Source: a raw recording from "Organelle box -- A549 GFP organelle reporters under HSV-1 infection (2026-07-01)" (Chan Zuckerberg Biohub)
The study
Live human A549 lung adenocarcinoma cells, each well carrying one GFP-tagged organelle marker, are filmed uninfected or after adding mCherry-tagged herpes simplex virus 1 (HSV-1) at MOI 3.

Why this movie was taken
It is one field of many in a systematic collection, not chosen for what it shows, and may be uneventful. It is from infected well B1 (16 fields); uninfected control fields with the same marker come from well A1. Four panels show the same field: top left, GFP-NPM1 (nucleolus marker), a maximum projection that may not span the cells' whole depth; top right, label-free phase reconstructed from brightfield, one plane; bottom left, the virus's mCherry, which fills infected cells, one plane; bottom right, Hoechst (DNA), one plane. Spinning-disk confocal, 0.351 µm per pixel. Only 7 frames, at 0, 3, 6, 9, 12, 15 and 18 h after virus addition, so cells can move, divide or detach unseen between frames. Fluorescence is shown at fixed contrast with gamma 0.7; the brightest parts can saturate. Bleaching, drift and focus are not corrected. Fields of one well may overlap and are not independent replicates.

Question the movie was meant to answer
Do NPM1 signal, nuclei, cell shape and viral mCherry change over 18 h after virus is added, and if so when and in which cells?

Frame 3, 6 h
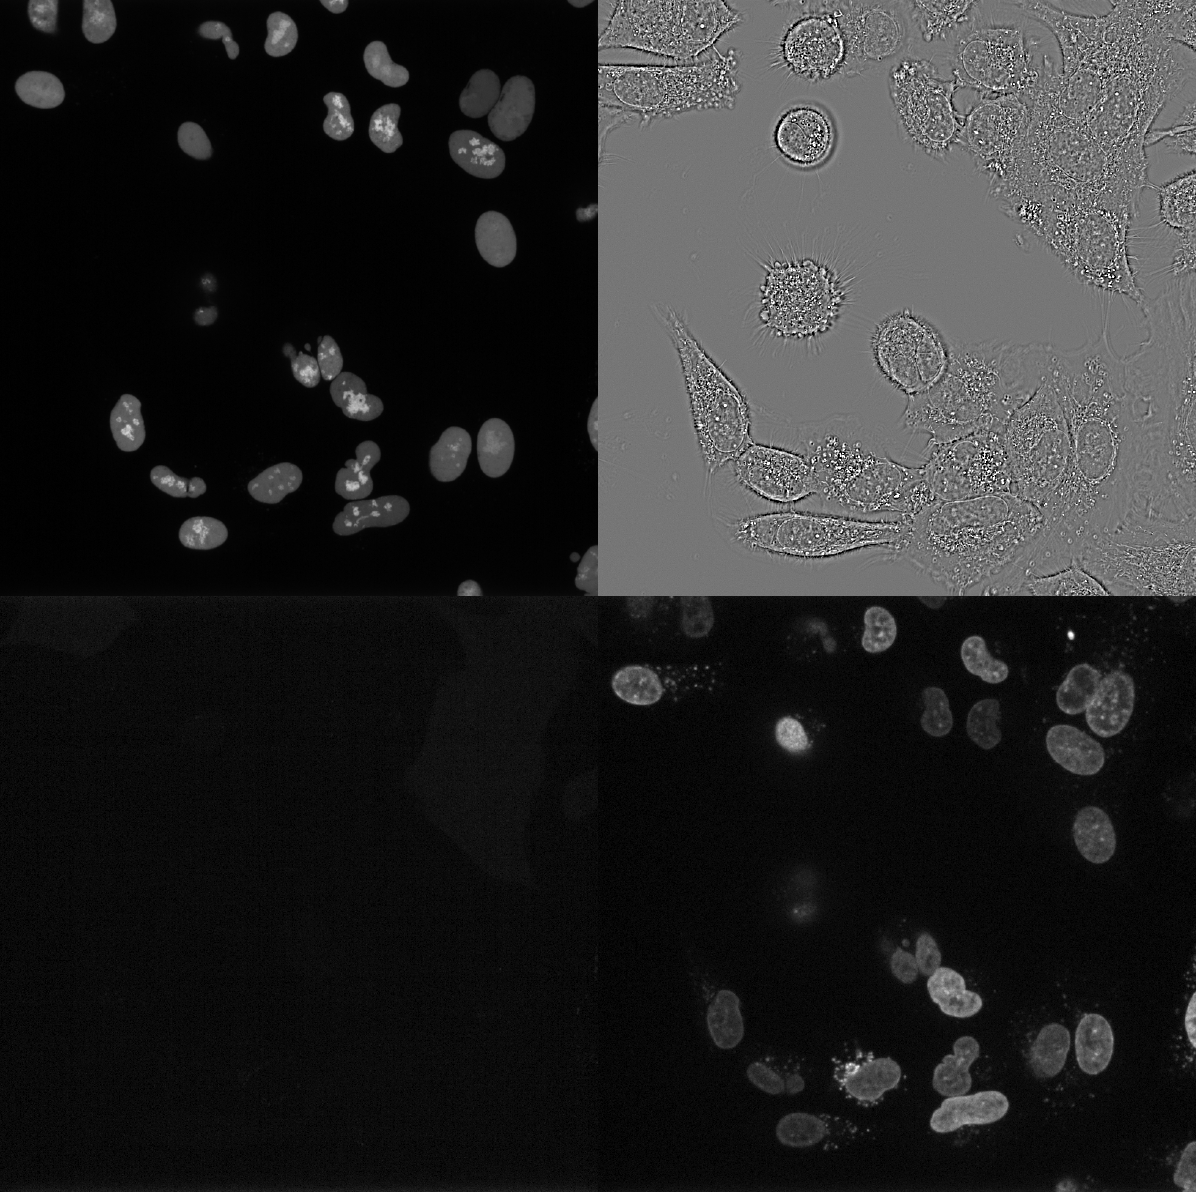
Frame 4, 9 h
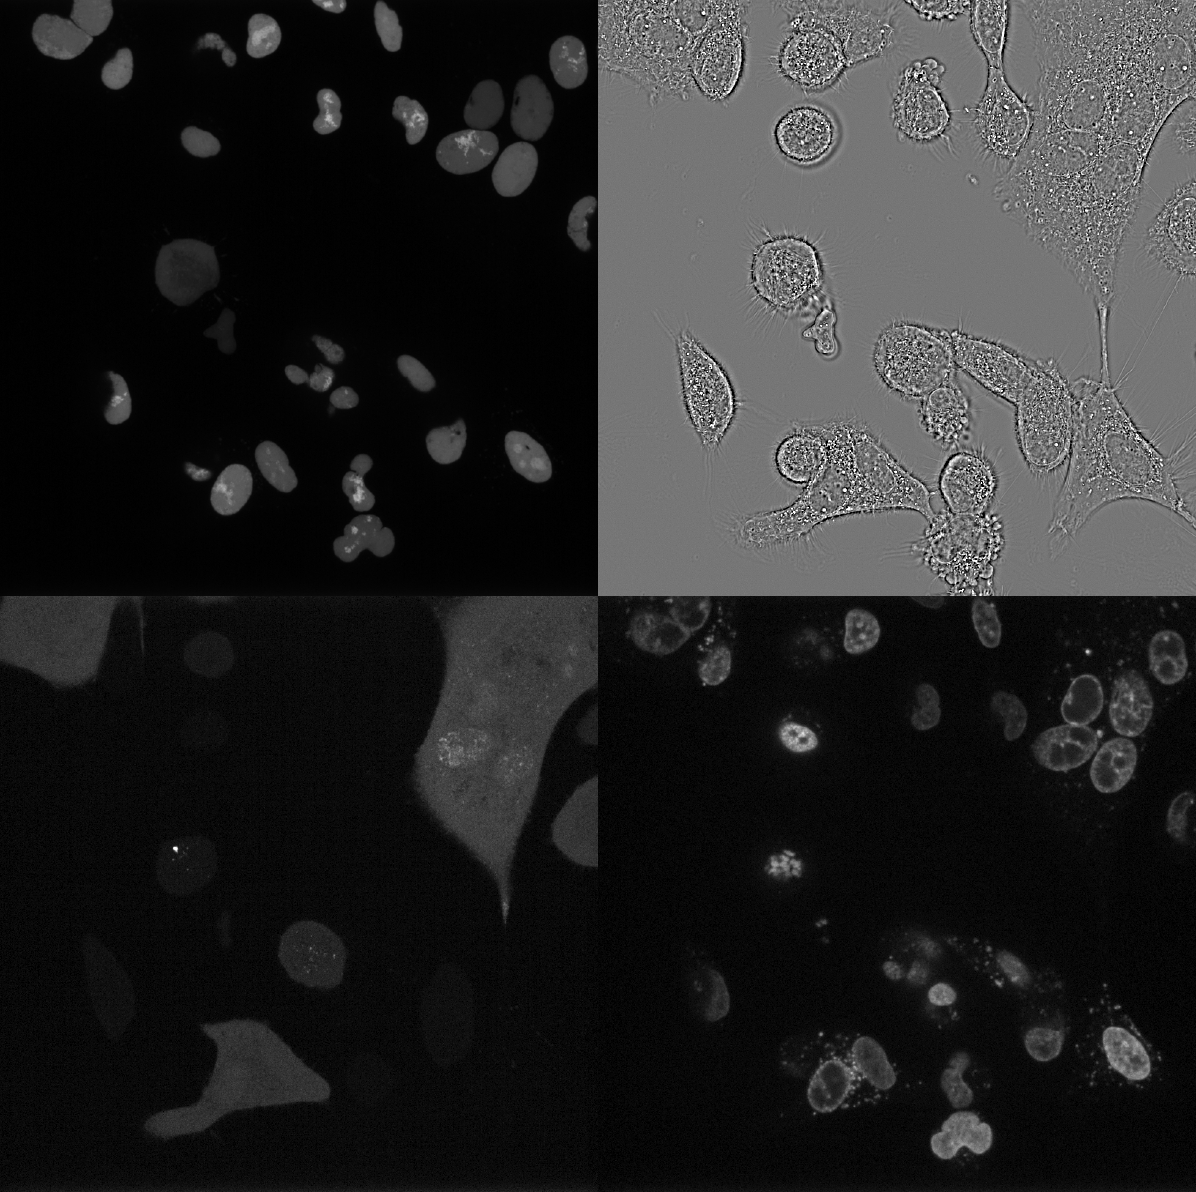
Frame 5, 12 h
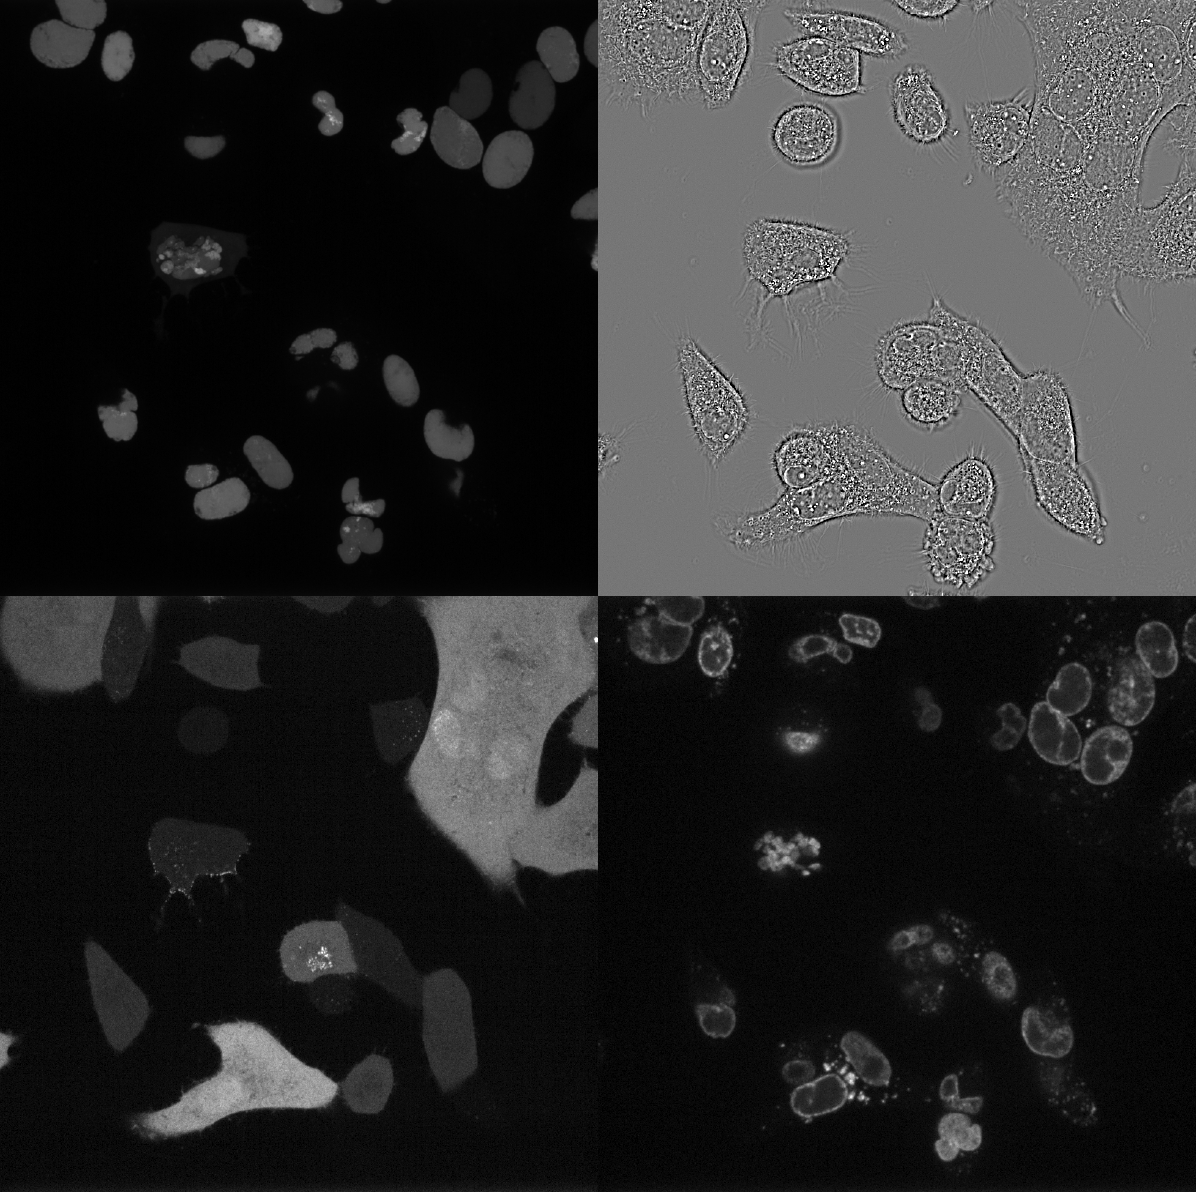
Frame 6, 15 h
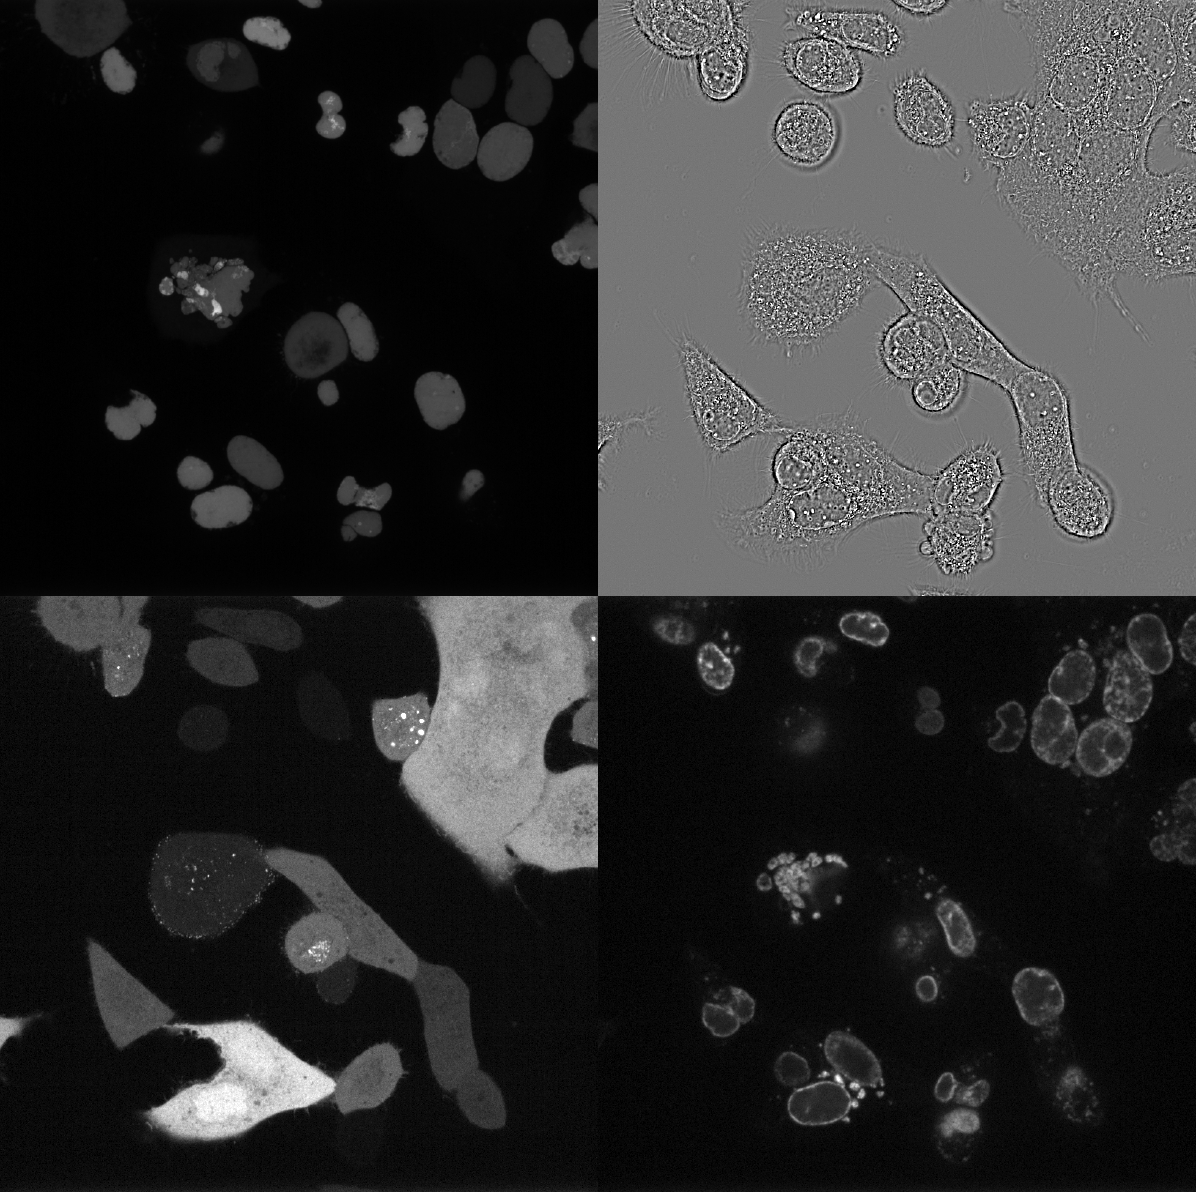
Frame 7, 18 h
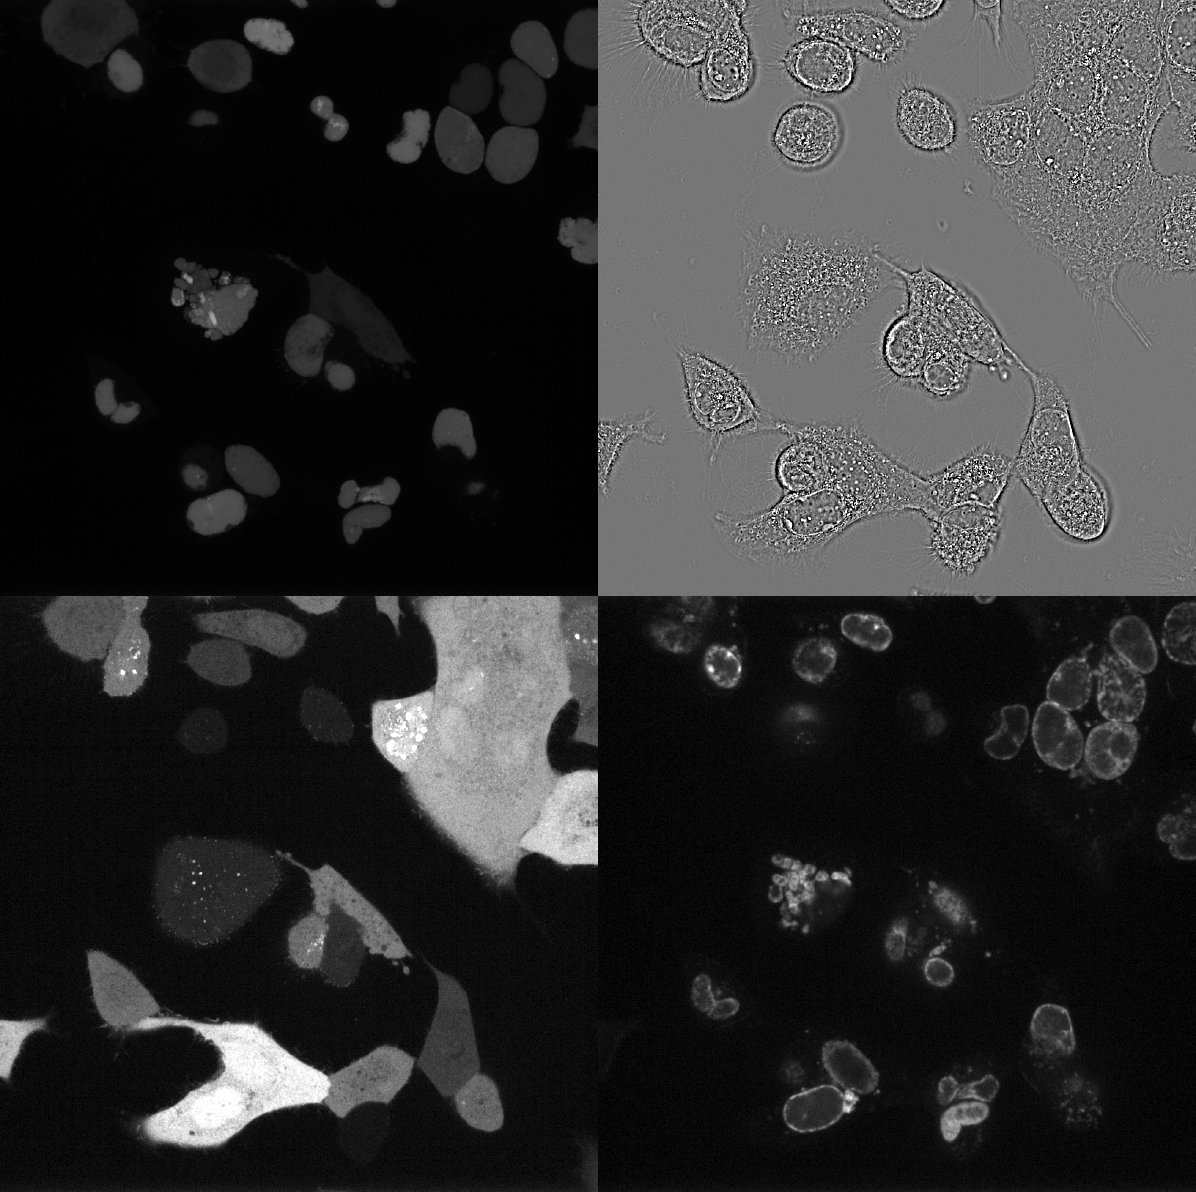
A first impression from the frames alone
Dim cells beside bright multinucleate bodies build up large, very bright mCherry foci without merging with them. Seen: at 12 h the sheet's small neighbour is dim. By 15 h it touches the sheet, is several-fold brighter and holds discrete round foci. By 18 h many foci brighter than the sheet's cytoplasm pack part of the cell, and its border with the sheet stays sharp. A cell beside the upper-left bright body also gains foci at 15-18 h. Known: mCherry is fairly resistant to acid and proteolysis, so it can accumulate in lysosomes. Inference: the cell may be engulfing sheet cytoplasm or debris (trogocytosis, phagocytosis) or sending its own mCherry to autolysosomes. Protein aggregates or viral assembly sites are alternatives. If the material is taken up, mCherry would not report infection alone. The diffuse rise in the same cell argues that it also expresses the reporter.

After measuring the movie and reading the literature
Bright viral-reporter spots not tied to neighbours
Some herpes-infected lung cells gather the virus's red reporter into very bright spots; we found no clear link to touching a brighter cell, and in the highlighted cell the first spots lie over its own nucleus, so eating the neighbour is an unlikely source, though what the spots are remains untested.

What cannot be tested comes first. The movie has no lysosome, membrane, capsid or aggregate marker and no way to label donor cells, so the nature of the spots is not decided here.

What is seen: both named cells build up bright mCherry spots (2 of 2). In the main one, diffuse signal rises from 43 to 301 to 657 linear units at 12, 15 and 18 h and ends above the neighbouring sheet. Spots are faint at 12 h, up to 2.7 µm and saturated at 15 h, and crowded at 18 h, while the border stays sharp. The second cell follows with fewer spots. Spot-bearing cells occur in 3 of 3 other infected fields, from the same well, and in none of 7 frames of one uninfected field. The observation stands, except that the cell already abuts the sheet and already has spots at 12 h.

The proposed cause, uptake from bright neighbours, is not supported. At 15 h, 14 of 41 cells with a brighter neighbour and 14 of 37 others had at least three spots (p 0.81). Without badly outlined cells this is 11 of 32 and 10 of 33 (p 0.79). Spots also occur in cells with no visible contact. In the main cell the first spots all lie over its nucleus, 11 of 11, where engulfed vesicles would not be expected. Its diffuse rise suggests it makes the reporter itself (inference).

Several measurements go against a simple reading. Under two stricter spot definitions, cells with brighter neighbours lead 6 of 32 to 2 of 33 and 11 of 32 to 6 of 33, neither significant (p 0.15 and 0.17), so a moderate contact effect on the brightest spots remains possible. Isolated cells are few (8). Early enrichment over the nucleus holds in only 2 of 7 cells tested at their earliest frame and fails in the second named cell (7 of 19). Across fields it is at chance. The nuclear claim is therefore limited to the main cell, and the spots are probably of more than one kind.

mCherry is a single plane, so projection did not create the spots, but overlap with a projected nuclear outline is not proof of being inside it. Saturation inflates late sizes.

I favour self-made viral reporter protein gathering in nuclear or juxtanuclear bodies (about 60%), then autolysosomes (25%), then uptake (12%). The nearest paper opened is PMC3432071, where tagged HSV-1 VP26 forms nuclear aggregates; PMC2752995 shows HSV-1 domains that collect misfolded GFP-tagged protein. The mCherry fusion is not named. What is left as new is only the live time course and its variation between A549 cells.

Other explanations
1. Uptake of neighbour material (trogocytosis, phagocytosis), about 12%. For: contact in both named cells; the non-significant lean for the brightest foci; non-nuclear foci in the second cell. Against: no link in the main contact test, the named cell's early nuclear foci, foci without visible contact, simultaneous diffuse rise. Three-hour gaps allow unseen earlier contact.
2. Own mCherry in autolysosomes, about 25%, mainly for cytoplasmic clusters. For: juxtanuclear clusters (main (320,350) at 12 h, 1/13 nuclear). Against: early foci over the named cell's nucleus. Untestable without a lysosome marker.
3. Imaging artefact, under 3%. Foci grow over three frames and are absent from the uninfected field; GFP is not raised at foci (ratios 0.94-1.03 in the named cell), against bleed-through. The mCherry is one plane, not a projection or average, so projection cannot create foci, but it can hide or reveal them, and it limits 'over the nucleus' to an in-plane overlap. Saturation can enlarge and merge late foci.
4. Refractile granules: phase excess at foci in only 1 of 11 cell-frames at p < 0.05 (p 0.003).

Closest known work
Nearest, opened: PMC3432071 (passages): HSV-1 with fluorescent-protein-tagged VP26 forms nuclear aggregates, depending on tag, cell type and stage. Same: bright nuclear foci of a virus-encoded fluorescent protein. Differs: defined fusion, mainly Vero cells fixed at 9 h in the passages read; here the tag is unknown, strongly diffuse, and many foci are cytoplasmic. Left as new: only the live 3-h time course and cell-to-cell variation in A549.
PMC2752995 (opened, passages): HSV-1 nuclear chaperone-enriched (VICE) domains take in misfolded GFP170*; model protein, 6 h, Vero cells.
PMC13399571 (opened, passages): plain mCherry puncta overlap LC3 in HeLa and HepG2, with proposed autolysosome-linked nuclear entry; no virus; supports rival 2.
PMC9327678 (not opened, abstract opening): vhs-GFP first in juxtanuclear clusters in HSV-1 infection.
PMC13367962 (not opened, abstract opening): antibody-dependent neutrophil trogocytosis against HSV; not epithelial uptake.

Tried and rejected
The first nuclear test used a mask that missed nuclei beside brighter ones; discarded. A check had cell-edge false foci and masks filling cells with leaked GFP; kept only as a noisy null. Some per-cell masks in a check (B1_8, B1_9) were loose. A check merged some touching cells (main 1 joins the upper-left bright body and its foci-bearing neighbour, yet counted as isolated); a check removed outlines judged merged or fragmentary by eye and varied the focus threshold. Main (190,260) at 9 h was dropped as an isolated example: its GFP is spread through the cell and its chromatin fragmented, probably mitosis, so its nuclear test is invalid. Phase and Hoechst contrast at foci gave no consistent signal.

